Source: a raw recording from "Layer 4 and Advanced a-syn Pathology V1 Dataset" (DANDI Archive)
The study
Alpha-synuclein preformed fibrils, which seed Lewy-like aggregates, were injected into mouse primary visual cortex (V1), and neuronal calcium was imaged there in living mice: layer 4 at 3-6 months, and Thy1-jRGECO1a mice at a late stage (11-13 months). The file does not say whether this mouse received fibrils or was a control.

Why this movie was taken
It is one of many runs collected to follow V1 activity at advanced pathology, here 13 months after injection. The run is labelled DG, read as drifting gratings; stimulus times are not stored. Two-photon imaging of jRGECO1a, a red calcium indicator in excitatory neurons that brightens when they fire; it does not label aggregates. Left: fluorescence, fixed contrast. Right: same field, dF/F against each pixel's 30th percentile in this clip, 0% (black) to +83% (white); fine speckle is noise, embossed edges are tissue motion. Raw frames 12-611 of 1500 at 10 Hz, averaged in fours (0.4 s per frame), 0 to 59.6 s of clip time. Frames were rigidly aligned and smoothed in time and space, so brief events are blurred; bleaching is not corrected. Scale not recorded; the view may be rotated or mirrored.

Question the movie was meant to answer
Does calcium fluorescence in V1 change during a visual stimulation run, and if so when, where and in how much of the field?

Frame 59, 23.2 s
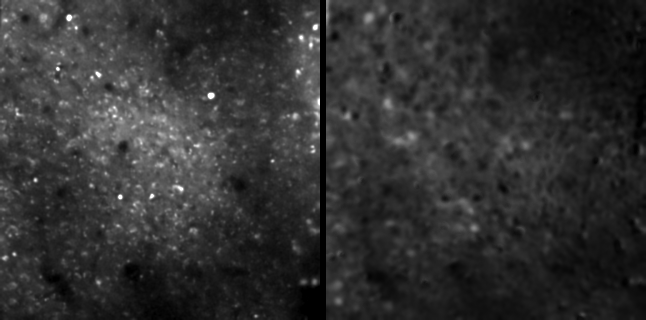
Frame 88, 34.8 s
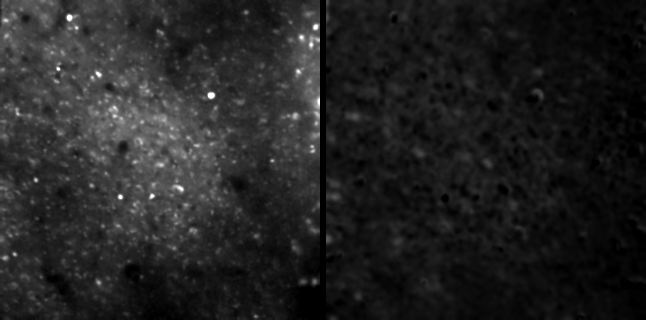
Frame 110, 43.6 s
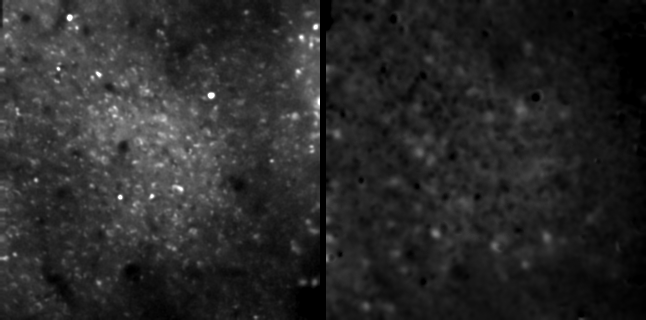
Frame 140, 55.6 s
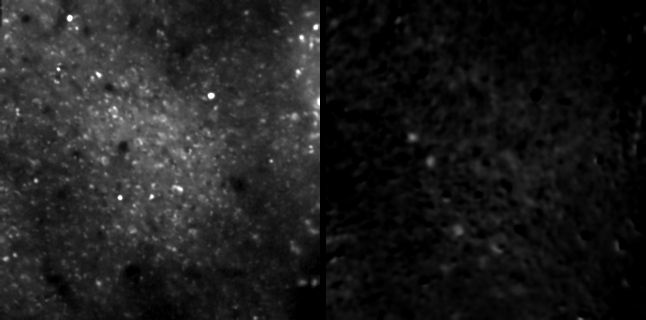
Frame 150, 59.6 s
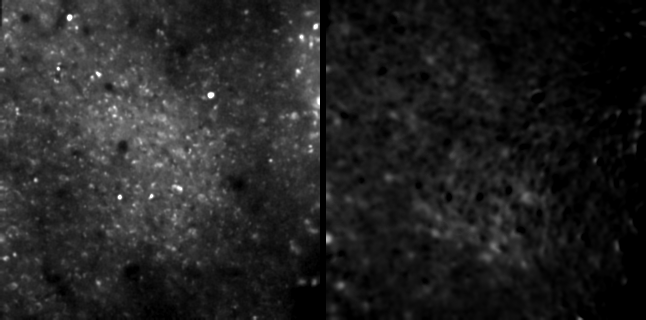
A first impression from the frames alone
The same soma groups seem to return about 32 s apart, possibly one full cycle of eight stimuli. Seen: two somata left of centre light up together at 23.6 s and again at 55.6-56.0 s, which is 32 s later. A different pair near the left edge stands out at 18.4 s and again at 49.2 s, about 31 s later. The notes also list the later-firing soma below the centre at 24.0 and 56.0 s, and its neighbour at 18.0 and 50.4 s. Inference: with a cycle of about 4 s, 32 s would fit eight stimulus directions shown in a fixed order. The network would then carry an identity code as well as a shared beat, which would be stronger evidence of visual drive than the 4 s rhythm alone. Limits: the clip holds fewer than two such periods, I compared sampled frames only, and some of these cells also fire at other times (one left-of-centre soma near 32.0 and 43.6-44.0 s, the other near 50.8 s).

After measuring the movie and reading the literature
A 32-second return of neurons is not established
Four of six named visual-cortex cells did light up twice about 32 seconds apart, but across 70 cells this delay ranked only second or third of 11 tested, so one minute of film cannot show that a loop of eight stimuli was repeating.

Two deciding tests could not be run: the full 1500-frame recording and the stimulus order are not available. One minute holds only six pairs of cycles 32 s apart.

Much of the field brightens about every 4 s, and activity patterns of 70 cells are most alike near multiples of 4 s. The question is whether particular cells return after exactly eight beats.

Four of six named cells have a detected pair of events 32 s apart. The two left of centre fire together near 24 and 55.6 s, and the cell below centre at 24.0 and 56.0 s. The left-edge pair has none detected, only weak bumps among others. The same cells also break the rule: events at 19.6-20.0 s have no partner at 52 s, and one at 50.4 s has none at 18.4 s. From event counts alone, the rough chance of at least one such pair is 39-91% in the four cells.

Across 70 cells, 32 s ranks third of 11 lags (z 1.8, p=0.034 uncorrected), below 28 s and 44 s. With slower detrending it ranks second (p=0.015-0.029; against neighbouring lags p about 0.04). Without the six named cells p=0.142. In 1 of 5 other movies, from the same mouse at 11 months, 32 s is the top lag (p=0.029-0.049). Three other grating movies show no such rise, and the spontaneous run reaches p=0.030 under one detrending. A planted 32 s code was usually found when half the cells carried it, but in only 35-47% of runs at 30%. A sparse fixed-order code is neither shown nor excluded.

The beat is firmer. In 5 of 5 grating movies (three mice, one weakly modulated) its phase agrees relative to recording start (p=0.004), and it is missing in the single spontaneous run, from another mouse. I infer stimulus timing. Its cause is untested: in three of the five, its absolute size hardly depends on tissue brightness, so screen light or out-of-focus signal may contribute.

Averaging to 0.4 s and smoothing blur event times by under a second and would not create a 32 s interval, but excerpting 60 s leaves few repeats, picking frames by eye favours coincidences, and detrending flatters long lags.

Cycle patterns are more structured than independent cells would give (0.095 vs 0.067): grating identity in unknown order, or spontaneous groups. Tuned subsets in Thy1-jRGECO1a V1 are already described (PMC6181368); nothing new is established beyond that.

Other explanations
1. Fixed-order cycle of eight stimuli, 32 s (about 15%). For: nominal p=0.015-0.034 here; top lag in 8549; two clean joint events. Against: never the top lag here, missing repeats at 52 s, depends on the named cells, absent in 8554 (same mouse, same age), 8445 and 8494. Power: an implanted 32 s code was detected in 78% of runs with half the cells coded at 3 SD, 95% with 80%, but 35-47% with 30% and 3-17% with 5-20% or weaker, so a sparse code cannot be excluded.
2. Stimulus identity in shuffled order (about 35%; can hold with the best explanation). For: structured cycle patterns, irregular lags. Untestable without the stimulus log.
3. Fixed cycle of another length (about 7%). 28 s: raised here and top in 8554 (z 2.4-2.7), not in 8549 or 8494. 44 s: top here (z 2.8; max-lag p=0.028) and in 8494 (2.4-2.9), but only 3 cycle pairs, dominated here by 8 and 52 s.
4. Spontaneous co-active groups or arousal riding on the beat (about 25%; can overlap). For: 8445, with a weak beat, has more structure (0.141). It does not explain a clock-locked beat.
5. Motion (about 3% for the named events): they stay compact after warping; focus shifts were not measured.

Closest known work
PMC6181368 (opened in part) is nearest: Thy1-jRGECO1a mice, two-photon V1, gratings in eight directions, subsets of tuned cells, 5 trials averaged. Same: indicator, area, stimulus type, subsets of responding cells. Differs: anaesthetised mice without fibrils, known stimulus times, no recurrence test. Left as new: nothing established; a 32 s loop, if true, would be ordinary tuning shown in fixed order. PMC8643497 (opened for stimulus passages only): cortical dysfunction after striatal fibril seeding; matched passages were references only. PMC7092962 (abstract only): about half of V1 cells are commonly reported to respond to gratings, varying with depth; bears on how many cells could carry a code.

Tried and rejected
- Could not be run: all 1500 raw frames (only 12-611 are in the clip), and comparison with a stimulus log (none stored).
- Per-cell circular shifts as a null: a 56 s wrap constrains the 28 s value; replaced by whole-population cycle-order shuffles.
- First implant control added signal to data already at p=0.035, so its 100% detection is invalid; redone in cycle-shuffled data.
- The shuffle null ignores slow autocorrelation, and detrending lowers short-lag values and so flatters long lags: 4-8 s is negative in most movies. Three detrendings compared.
- Cycle start 10, 13, 17: 32 s p=0.035, 0.033, 0.077; 28 s had the lower p each time.
- ROI number 20-70: 28 and 44 s exceed 32 s at every size with the standard detrending, but 28 s does not clearly exceed it with slower detrending.
- ROIs were chosen from the same clip by their largest transients.

